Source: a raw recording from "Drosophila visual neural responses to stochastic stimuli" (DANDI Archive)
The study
The authors image neurons of the motion-detection circuit in the optic lobe of living fruit flies viewing visual stimuli. They alter ion channel expression in single cell types to ask how the timing of excitatory and inhibitory inputs relates to the speed tuning of motion detection. Tm3 neurons are excitatory medulla inputs to the direction-selective T4 cells.

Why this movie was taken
It is one of many recordings, collected to measure response dynamics of individual cell types with and without manipulation. This is a female control fly with no manipulation listed (Tm3_GC6f). Tm3 neurons express GCaMP6f (brighter when calcium rises; 930 nm excitation). One grayscale fluorescence panel. The clip is an excerpt, raw frames 6765-7544 of 11368, four averaged per frame: 195 frames, 0 to 59.69 s, about 0.31 s apart, assuming the stated 13 Hz (the series header says 3 Hz, taken to be an error). Averaging hides faster changes. What was shown during this clip is not stored. Stripes or uniform flicker are probably stray stimulus light; black margins and jumps can come from motion correction, and 21 raw frames were shifted back. Smoothed by 1 px, fixed contrast, enlarged 2x; bleaching uncorrected; scale not recorded; orientation may be rotated or mirrored.

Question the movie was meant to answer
How does calcium in unmanipulated Tm3 neurons vary over time during a visual stimulus session, and where in the field?

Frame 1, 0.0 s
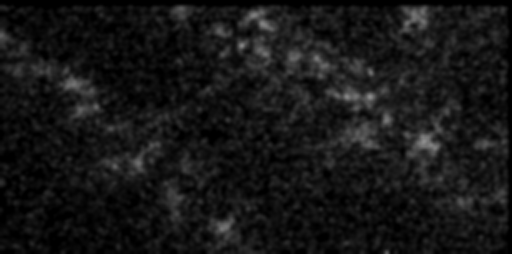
Tm3 neurons are columnar cells that carry brightness increments through the fly's medulla. From other work, photoreceptors drive the lamina neuron L1, whose sign-inverting glutamatergic synapse makes Tm3 depolarise when light increases. Tm3 then releases acetylcholine onto T4 dendrites in medulla layer M10, and its axon continues to the lobula. T4 compares this central excitation with differently timed, spatially offset inputs, including delayed inhibition, to compute direction, so Tm3 kinetics could help set which speeds T4 prefers. Depolarisation opens voltage-gated calcium channels, and GCaMP6f reports the resulting calcium over hundreds of milliseconds. This unmanipulated fly supplies the reference against which altered channel expression can be judged.

Here the Tm3 processes appear as small, separate clusters strung along two sloping bands, probably arbors or terminals of neighbouring columns within neuropil layers; which layers, the frame cannot settle. Labelling is weak between clusters, as expected if thin connecting neurites hold little indicator or leave the focal plane. Most clusters are dim, consistent with modest calcium, since GCaMP6f fluoresces weakly near rest. A few are brighter, but a single frame cannot distinguish higher calcium from more indicator or more membrane in focus. Only changes over time can reveal activity.

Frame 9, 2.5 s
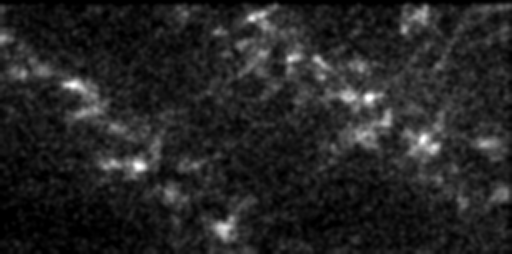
Tm3 calcium rises nearly together across many columns at the end of this interval. Until 1.5 s the clusters stay dim, with only small, uneven flicker. By 2.2 s a few in both bands brighten, and by 2.5 s most clusters along both do, some strongly, while the tissue between them stays much darker. That restriction to Tm3 processes argues against stray stimulus light, which would lift the whole field.

Such a shared rise would fit a brightness increment covering many columns, relayed through L1, but the stimulus is unknown. If the two bands are arbors of the same cells in different layers, depolarisation spreading along each neurite would explain why both rise together. The onset, within about a second, suits calcium entry reported by GCaMP6f, though averaging blurs any order between columns. Fine neurites also become visible, so a small focal shift could contribute; a decline with the clusters still in sharp focus would favour calcium.

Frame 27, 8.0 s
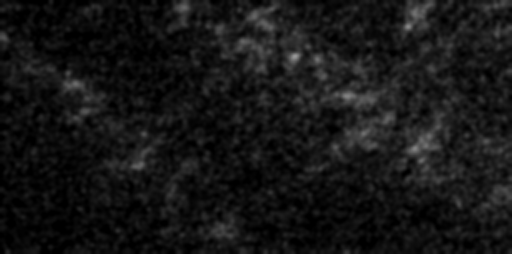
Tm3 calcium stays raised but fluctuates until about 7 s, then falls across the columns. Both bands dim for a single frame at 3.4 s and are bright again by 3.7 s; a weaker dip follows at 4.9 s, and the signal is highest near 5.8 s. At 3.4 s even arbor-free tissue drops below its resting level after brightening at 3.1 s, while the arbors stay well above theirs. Arbor fluorescence cannot explain that, so it is probably stray stimulus light, and the dip would then be Tm3 following a brief darkening. In other work Tm3 responds transiently to brightness steps (PMC12672718), so changing contrast would sustain several seconds of signal better than one maintained step.

The final fall begins by 7.1 s. At 7.7 s the lower-band arbors are nearly back to rest while still sharp and in place, so this is reduced calcium entry followed by extrusion and GCaMP6f unbinding, before the blur at 8.0 s. The upper band falls slightly later, and the cluster beyond it holds its signal until 7.7 s.

Fine neurites run obliquely between the bands, supporting arbors of shared cells in different layers, though none is traced completely.

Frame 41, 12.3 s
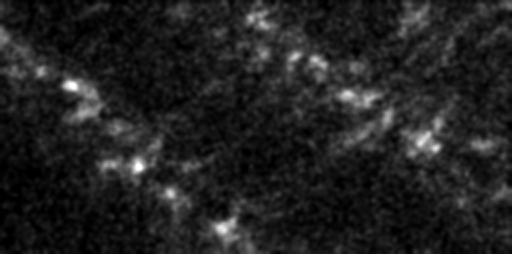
Tm3 calcium stays low from about 8.3 to 12.0 s, then rises again across many columns by 12.3 s. The near-disappearances at 8.3 and 9.5 s are not further calcium loss: even the dim arbors smear away, at 9.5 s an empty margin marks a sideways correction, and individual arbors return within a frame or two. Either brain movement or poor alignment of dim frames could cause them.

In between, the same arbors are recognisable and steadily dim, and at 10.8 s fine neurites are sharp while most clusters stay weak, as expected for a low-calcium state. Arbor-free tissue also stops flickering here, which suggests a steady screen with little to excite Tm3 if that flicker is stray stimulus light.

Most of the rise comes within 0.3 s, between 12.0 and 12.3 s. The lower band more than doubles and leads, the upper band follows, and the cluster beyond it has gained only a little so far. Renewed L1-driven depolarisation would fit. The lower-band lead could reflect faster or stronger calcium entry there, or better focus, since the clusters sharpen as they brighten.

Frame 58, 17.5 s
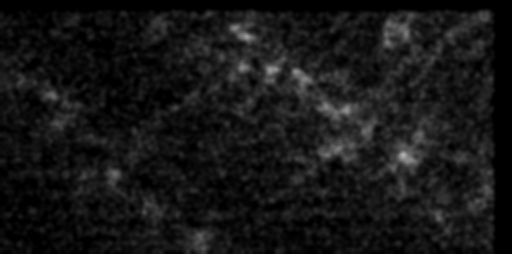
Tm3 calcium stays raised across many columns for nearly five seconds, until 16.9 s, then falls within about 0.3 s. The upper-band arbors catch up with the lower band by 12.6 s, and the cluster beyond them also rises, to more than one and a half times its low level. Both bands dip at 14.5 to 14.8 s while fine neurites stay visible and arbors stay in place, then recover by 15.4 s. Arbor-free tissue brightens and darkens repeatedly during this period, probably stray light from a changing stimulus, so the dip fits a brief lull in L1-driven excitation.

A thin neurite, most continuous at 14.8 s, runs from an upper-band cluster almost to a lower-band one. This strengthens the case that single Tm3 cells supply both layers and that depolarisation spreading along the neurite couples them.

At 17.2 s the arbors smear as the brain moves. By 17.5 s they are displaced but individually resolved again, and both bands are dim. The displacement therefore does not account for the fall, and calcium has most probably dropped, although the lower band may also have lost some focus.

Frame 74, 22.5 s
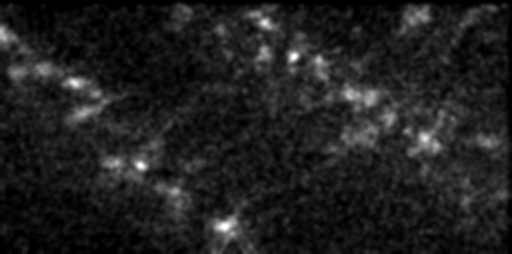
Tm3 calcium remains low until 22.2 s, then rises across many columns by 22.5 s. The brain stays displaced until about 18.8 s, with upper-band arbors sharp at 18.5 s yet dim, and is back near its usual position by 19.4 s. The arbors then hold the same low level through 20.9 s, so the fall near 17.2 s was a real and lasting calcium decline. The near-disappearance at 21.5 s is movement or misalignment, since every arbor blurs together, and the arbors are recognisable and still dim at 21.8 and 22.2 s.

The rise takes about 0.3 s. Lower-band signal doubles and leads, the upper band follows closely, and the cluster beyond it gains less so far. Sharper focus contributes, but this uneven gain favours calcium entry.

This is the third shared rise, after those near 2.2 and 12.1 s. Their roughly ten-second spacing, with flicker of arbor-free tissue during the high periods and not during this low one, suggests L1-driven depolarisation by a repeating, changing stimulus. What was shown is not recorded, and three rises are few.

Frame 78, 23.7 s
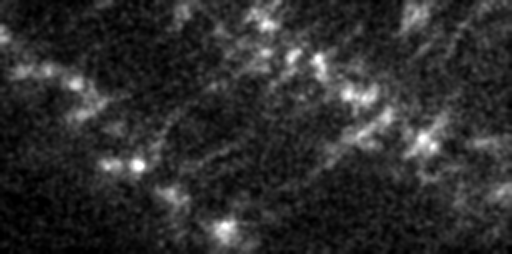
Tm3 calcium climbs further across many columns, peaking in both bands at 23.4 s. The climb is not smooth: most arbors, including the cluster beyond the upper band, dim at 23.1 s and brighten again within about 0.3 s. The arbors keep their places and fine neurites stay visible, so defocus is unlikely. Arbor-free tissue brightens at 22.8 s, falls at 23.1 s and brightens again at 23.4 s, as stray light from a flickering stimulus would. A brief darkening that interrupts L1-driven excitation therefore fits best, though the stimulus itself is not recorded.

By 23.7 s both bands have slipped from the peak, the lower band slightly more, while the outer cluster is still rising. Several lower-band arbors also soften as neurites sharpen, so a small focal tilt cannot be separated from a real difference between layers.

One curved neurite now runs from beside a bright lower-band arbor almost to the upper band, and another extends from an upper-band arbor toward the lower band. These add to the evidence that single Tm3 cells supply both layers, which would let depolarisation reach both together.

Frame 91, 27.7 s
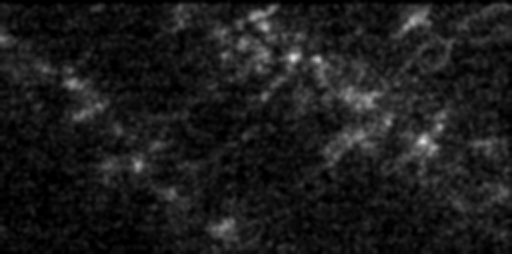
Tm3 calcium stays raised across many columns until 27.1 s, then falls in most arbors of both bands by 27.7 s. This is a clear fall: the arbors keep their positions and remain recognisable. By 27.7 s the lower band has lost more than half of its signal above background, the upper band about a third, and the cluster beyond the upper band somewhat less. Reduced calcium entry, followed by clearance and GCaMP6f unbinding, would fit the speed. The order could reflect slower clearance toward the upper layer and beyond, though a slight focal change also contributes, since a looped neurite appears near that cluster.

The third high period therefore lasts about five seconds. With earlier falls near 7.5 and 17.1 s, rises and falls each recur about every ten seconds, strengthening the case for alternating stimulus epochs. Arbor-free tissue flickers throughout the high period, sometimes below its resting level, as at 25.5 s. If this is stray stimulus light, Tm3 is being driven by changing brightness rather than one steady step.

At 24.9 s a neurite runs almost unbroken from an upper-band arbor to a lower-band one, the best evidence yet that single Tm3 cells supply both layers.

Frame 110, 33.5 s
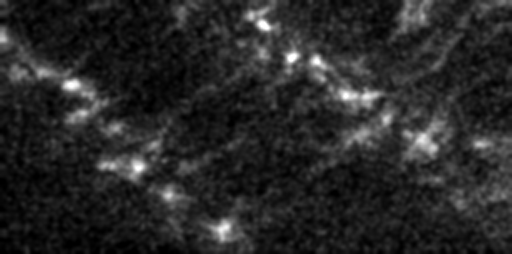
Tm3 calcium finishes falling at different speeds in the two bands, stays low, then rises across many columns by 32.6 s. The lower band is at its resting level by 28.0 s, whereas the upper band and the cluster beyond it fade more slowly, over about two seconds. Calcium may clear more slowly there, or a focal tilt may favour those arbors. From about 29.5 to 31.1 s the signal is low and nearly flat. The further loss at 31.4 and 31.7 s includes blurring, so its depth is not a calcium minimum.

The rise begins between 32.3 and 32.6 s. The lower band doubles within that step; the upper band and the outer cluster continue upward through 33.2 s, the cluster ending about three quarters above its low level. Arbor-free tissue also jumps in brightness at 32.6 s, more than at any earlier rise, then falls below rest at 33.2 s. The arbors rise well beyond that background and stay high, so calcium entry during renewed L1-driven depolarisation is the best fit, probably started by a bright phase of the stimulus.

This fourth shared rise, after those near 2.2, 12.1 and 22.3 s, makes the ten-second rhythm hard to attribute to chance.

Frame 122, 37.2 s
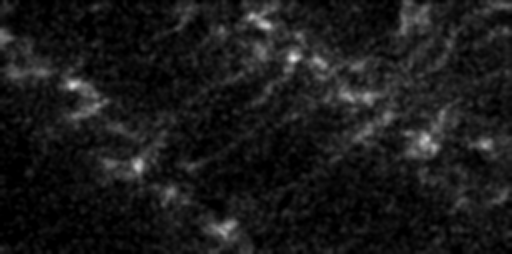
Tm3 calcium stays raised in both bands until at least 36.9 s, with frame-to-frame fluctuations, then dips across the columns at 37.2 s. The cluster beyond the upper band follows the same pattern, raised through this period and dimming at 36.3 to 36.6 s and at 37.2 s, though its changes are smaller than those of the lower band.

At 37.2 s the arbors keep their positions and fine neurites remain visible, so general defocus does not explain the loss. The arbors remain about twice as bright above background as during the preceding low period in the lower band, so calcium has not returned to rest. Arbor-free tissue darkens below its usual level in the same frame, as at 3.4 and 23.1 s, when the arbors recovered at once. A short darkening of a flickering stimulus, pausing L1-driven excitation, is therefore likely, although the ten-second rhythm also predicts the end of this high period within about half a second.

The flicker of arbor-free tissue during the high period, and its near absence in the low one before it, supports visual epochs of changing contrast that gate Tm3.

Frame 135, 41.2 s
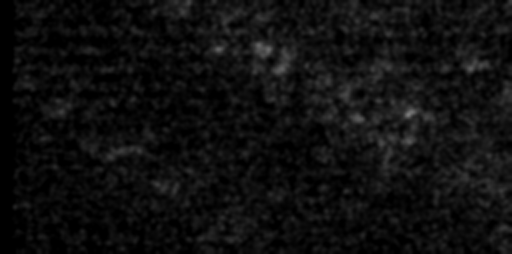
Tm3 calcium recovers partly at 37.5 s, then falls in the sustained way by 37.8 s and stays low, with no new shared rise by 41.2 s. The dimming at 37.2 s was therefore a brief dip. The fall comes about ten seconds after that near 27.6 s. Lower-band arbors lose most of their signal by 37.8 s and are at rest by 38.2 s. Upper-band arbors remain recognisable as small spots until about 38.5 s, and the cluster beyond them holds most of its signal at 37.8 s before it too declines. Calcium might clear more slowly in those layers, but a slight focal tilt could produce the same lag. At 40.0 and 40.6 s the arbors are back near their usual positions yet dim, with arbor-free tissue steady, which fits GCaMP6f near rest and little L1-driven excitation.

The blurred or displaced arbors at 39.4, 40.9 and 41.2 s do not show further calcium loss. Similar disruptions at 9.5, 21.5 and 31.7 s also fell in low-calcium periods. The fly may move in step with the epochs, or dim arbors may give motion correction too little to align.

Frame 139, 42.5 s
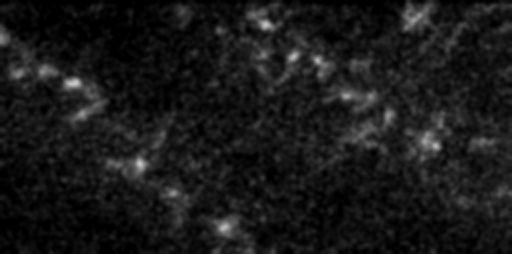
Tm3 calcium begins to rise again across many columns by 42.5 s, opening the fifth high period about ten seconds after the rise near 32.5 s. The arbors first return from the disruption, blurred at 41.5 and 41.8 s, so their early brightening mostly reflects recovered focus or alignment. By 42.2 s individual arbors are recognisable but still near their low level. Within the next 0.3 s the lower band nearly doubles, the upper band gains about a third, and the cluster beyond the upper band gains by more than half.

Arbor-free tissue stays at its resting brightness in this step, so an overall change in light does not explain the gain. It fits rapid calcium entry during renewed L1-driven excitation, although the arbors are still sharpening, which contributes and hides the exact onset.

The rise arrives when the earlier rhythm predicted, strengthening the case for repeating stimulus epochs. Disruptions also came about a second before the rises near 22.3 and 32.5 s, so movement linked to the epochs remains possible.

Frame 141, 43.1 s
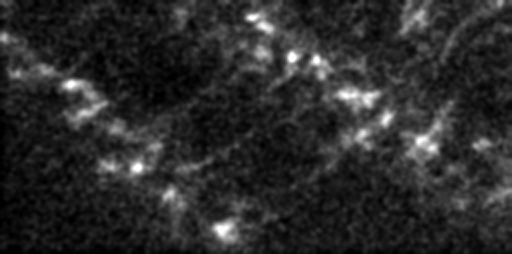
Tm3 calcium climbs further in both bands, completing the fifth shared rise within about 0.6 s of 42.5 s. The lower-band arbors gain most of their brightness by 42.8 s, whereas the upper-band arbors make their largest gain by 43.1 s. The cluster beyond the upper band is unchanged at 42.8 s and brighter at 43.1 s, so it takes part, with a smaller rise.

Arbor-free tissue also brightens at 43.1 s, probably stray stimulus light, but the arbors gain far more than their surroundings and the lower band had already risen while that background was at rest. Rapid calcium entry during L1-driven depolarisation remains the best fit.

The lower band also led near 12.1 s and faded first near 37.7 s. Calcium may therefore build and clear faster in that layer, perhaps through smaller processes or different channels and pumps. But the upper arbors sharpen as they brighten, so a focal tilt recurring with each epoch could mimic this lag.

Thin neurites crossing between the bands become clearer, one leaving the lower band toward the upper, again consistent with shared cells, though none is traced completely.

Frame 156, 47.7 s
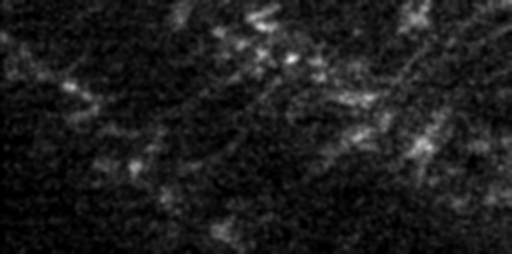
Tm3 calcium stays raised across many columns until about 47.4 s, then falls in most arbors by 47.7 s, ending a fifth high period of about five seconds. The arbors keep their positions and fine neurites remain visible, so reduced calcium entry followed by clearance explains the fall better than a general loss of focus. The cluster beyond the upper band, raised throughout this period like the arbors, has lost little by 47.7 s. The fall comes about ten seconds after the one near 37.7 s, as expected if stimulus epochs gate L1-driven excitation, and arbor-free tissue flickers through the high period and quietens as it ends.

Lower-band arbors lose the most signal, while several upper-band spots persist, repeating the order seen near 37.7 s. Faster clearance in that layer is possible, but new spots beside the upper band at 47.7 s suggest that a focal shift contributes.

At 43.7 s a neurite runs almost continuously from the upper band to the far lower-band arbor, and at 45.5 s a forked neurite leaves another lower-band arbor toward the upper band. Both support single Tm3 cells supplying both layers.

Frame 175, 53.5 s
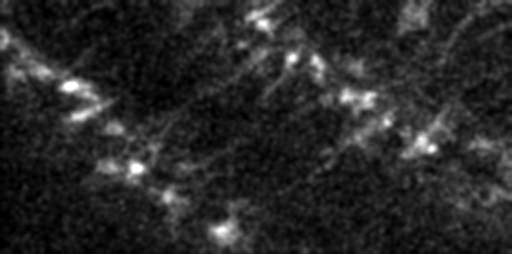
Tm3 calcium finishes falling by 48.6 s, stays low until about 52.3 s, then rises across many columns by 52.6 s. At 49.5 and 50.5 s the same arbors are recognisable but dim, and the cluster beyond the upper band has also fallen to its low level, so low calcium with little L1-driven excitation explains the trough better than defocus. The arbor-free tissue is steady meanwhile. At 51.7 s the arbors blur but most stay in place, so that further dimming is not reliable calcium loss.

The sixth shared rise again comes about ten seconds after the last, as repeating stimulus epochs would predict. Lower-band arbors double and are already bright at 52.6 s, whereas the upper band climbs more gradually through 53.5 s. The outer cluster rises too, by about a quarter at 52.6 s and to over one and a half times its low level by 52.9 s. This repeats the lag near 12.1 and 43.1 s and would fit faster calcium build-up in the lower layer. However, upper-band arbors and nearby neurites sharpen over the same interval, so a recurring focal tilt still cannot be excluded.

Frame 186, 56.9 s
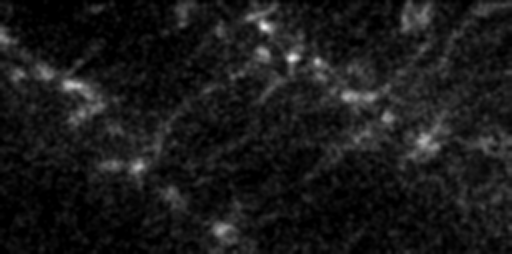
Tm3 calcium stays raised across many columns for most of this interval, but it fluctuates, with the clearest dip at 54.8 s. The upper band is near its brightest at 54.5 s; one frame later both bands and the cluster beyond the upper band have each lost about a third of their signal, and all recover within about 0.6 s, the lower band first. Arbors hold their positions and fine neurites stay visible, so defocus is unlikely. Arbor-free tissue darkens in the same frame, as in the dips at 3.4 and 23.1 s. If that is stray stimulus light, Tm3 is following a brief darkening within an epoch of changing contrast. The match is not one-to-one, since other dark frames, such as 25.5 and 33.2 s, brought no dip.

By 56.9 s most arbors are dim again, the outer cluster included, and arbor-free tissue darkens once more. This may be another dip or the beginning of the fall expected near 57.7 s. Arbors at 56.3 s also shift in focus, so the decline is not smooth.

At 54.2 and 56.9 s a curved neurite runs almost unbroken from beside a lower-band arbor to the upper band, further support for single Tm3 cells supplying both layers.

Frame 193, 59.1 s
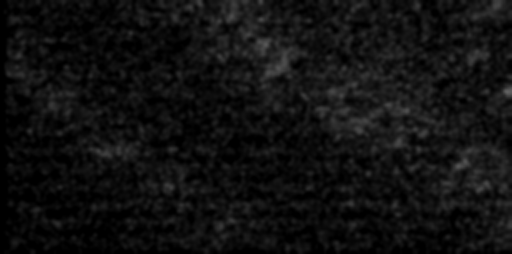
Tm3 calcium recovers briefly, then falls across most columns, closing the sixth high period after about five seconds. The weakening at 56.9 s was therefore another dip, not the start of the final fall: arbors in both bands brighten by 57.2 s, most strongly in the lower band, probably through a short return of L1-driven excitation.

The sustained fall begins between 57.5 and 57.8 s, about ten seconds after the one near 47.7 s, as repeating stimulus epochs would predict. Lower-band arbors again dim first while several upper-band spots persist, which fits faster calcium clearance there, though a recurring focal tilt remains possible. At 58.5 s some loss is blur, but by 58.8 s the arbors are recognisable in place and still dim, with the outer cluster visible, supporting low calcium.

At 59.1 s the brain has shifted and all arbors smear together, so this near-disappearance does not show further calcium loss.

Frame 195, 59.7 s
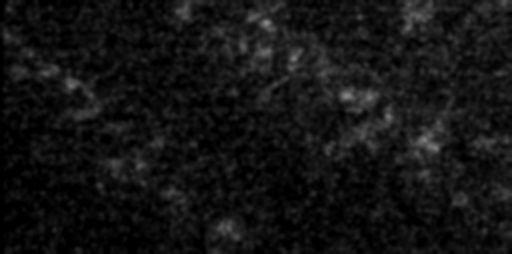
Tm3 calcium probably remains low across both bands, with no new shared rise before the clip ends. The arbors reappear within about 0.3 s of the smear at 59.1 s, so that loss was movement or misalignment. By 59.7 s they are recognisable but dim, the outer cluster is visible again, and a short neurite leaves an upper-band arbor toward the lower band. Low calcium with little L1-driven excitation fits this better than defocus. Small brightness differences from 59.4 s are unreliable because arbors still shift and change shape.

The smear at 59.1 s came about three seconds before the next expected rise, near 62.5 s, like that at 39.4 s. This weakens the idea that disruptions simply precede each rise, and makes poor alignment of dim arbors at least as plausible as movement timed to the epochs.

Over the clip, six shared calcium rises about ten seconds apart favour repeating stimulus epochs, though the stimulus itself is unknown.

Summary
Tm3 neurons carry brightness increments through the medulla to T4. From other work, L1 drives Tm3 through sign-inverting glutamate receptors (PMC6845231), and depolarisation opens calcium channels; GCaMP6f reports the calcium that enters. Here Tm3 arbors lie in two bands, probably two layers supplied by the same cells, since neurites run almost unbroken between them at 24.9, 43.7 and 54.2 s. In two other control flies, cell bodies lie beside the sparser of two similar bands, so the lower band is probably the outermost medulla layer.

Calcium is low at first, then rises across many columns near 2.2, 12.1, 22.3, 32.5, 42.5 and 52.5 s. Each high period lasts about five seconds and ends near 7.5, 17.1, 27.6, 37.7, 47.6 and 57.8 s. Rises and falls are mostly complete within a second, although the upper band took about two to settle after 27.7 s. One-frame dips (such as 3.4, 23.1, 37.2 and 54.8 s) interrupt the high periods.

Arbor-free tissue flickers about three times more strongly in the high periods than in the low ones, sometimes falling below its resting level. Arbor fluorescence cannot do that, so this is probably stray light from a stimulus that flickers in alternating epochs. L1-driven excitation gated by those epochs is the likeliest cause. The other two control flies show the same ten-second rhythm. Brain movement or misalignment blurred the arbors at 8.3, 9.5, 21.5, 31.7, 39.4, 40.9, 41.2 and 59.1 s, so those losses do not measure calcium; at 17.5 s the arbors were displaced but resolved.

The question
The movie answers this in large part. Over time, Tm3 calcium alternates between high and low periods about every ten seconds. The clearest evidence is the falls at 7.7, 27.7, 37.8 and 47.7 s, when arbors dim while staying in place, and the rises that return them to the same brightness. In the field, every labelled region takes part: signal above local background rises about 2.9-fold in the lower band, 2.3-fold in the upper band and 1.7-fold in the cluster beyond it. The stimulus itself is not stored, so its pattern and exact onset are unknown. Movement, focal tilt and four-frame averaging limit amplitudes, onsets and differences between columns.

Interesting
1. Tm3 calcium stays raised for about five seconds, with brief dips, although Tm3 responds transiently to brightness steps in other work (PMC12672718). Changing contrast within each epoch could re-excite it: arbor signal and stray light vary together frame by frame, weakly but more than chance. Some dark frames bring no dip. Confidence is high for the sustained signal, moderate for the link. Test: align unaveraged traces to the stimulus record and compare steady light with flicker.

2. In all six falls the lower band fades first, then the upper band, then the outer cluster, by about 0.05 to 0.5 s, and the lower band leads the upper in the rises. Calcium entry or clearance may differ between layers of one cell. Confidence is low: the lags are close to the frame interval, a recurring focal tilt could mimic them, and two other control flies show no consistent order between layers. Test: image single labelled Tm3 cells volumetrically with a calcium-independent red marker.

3. The cluster beyond the upper band rises in every epoch but by a smaller factor. It may be a deeper Tm3 compartment with weaker calcium entry, or carry more signal that does not depend on activity. Confidence is high for the smaller change, low for the cause. Test: trace it in a z-stack and measure it in unaveraged frames.

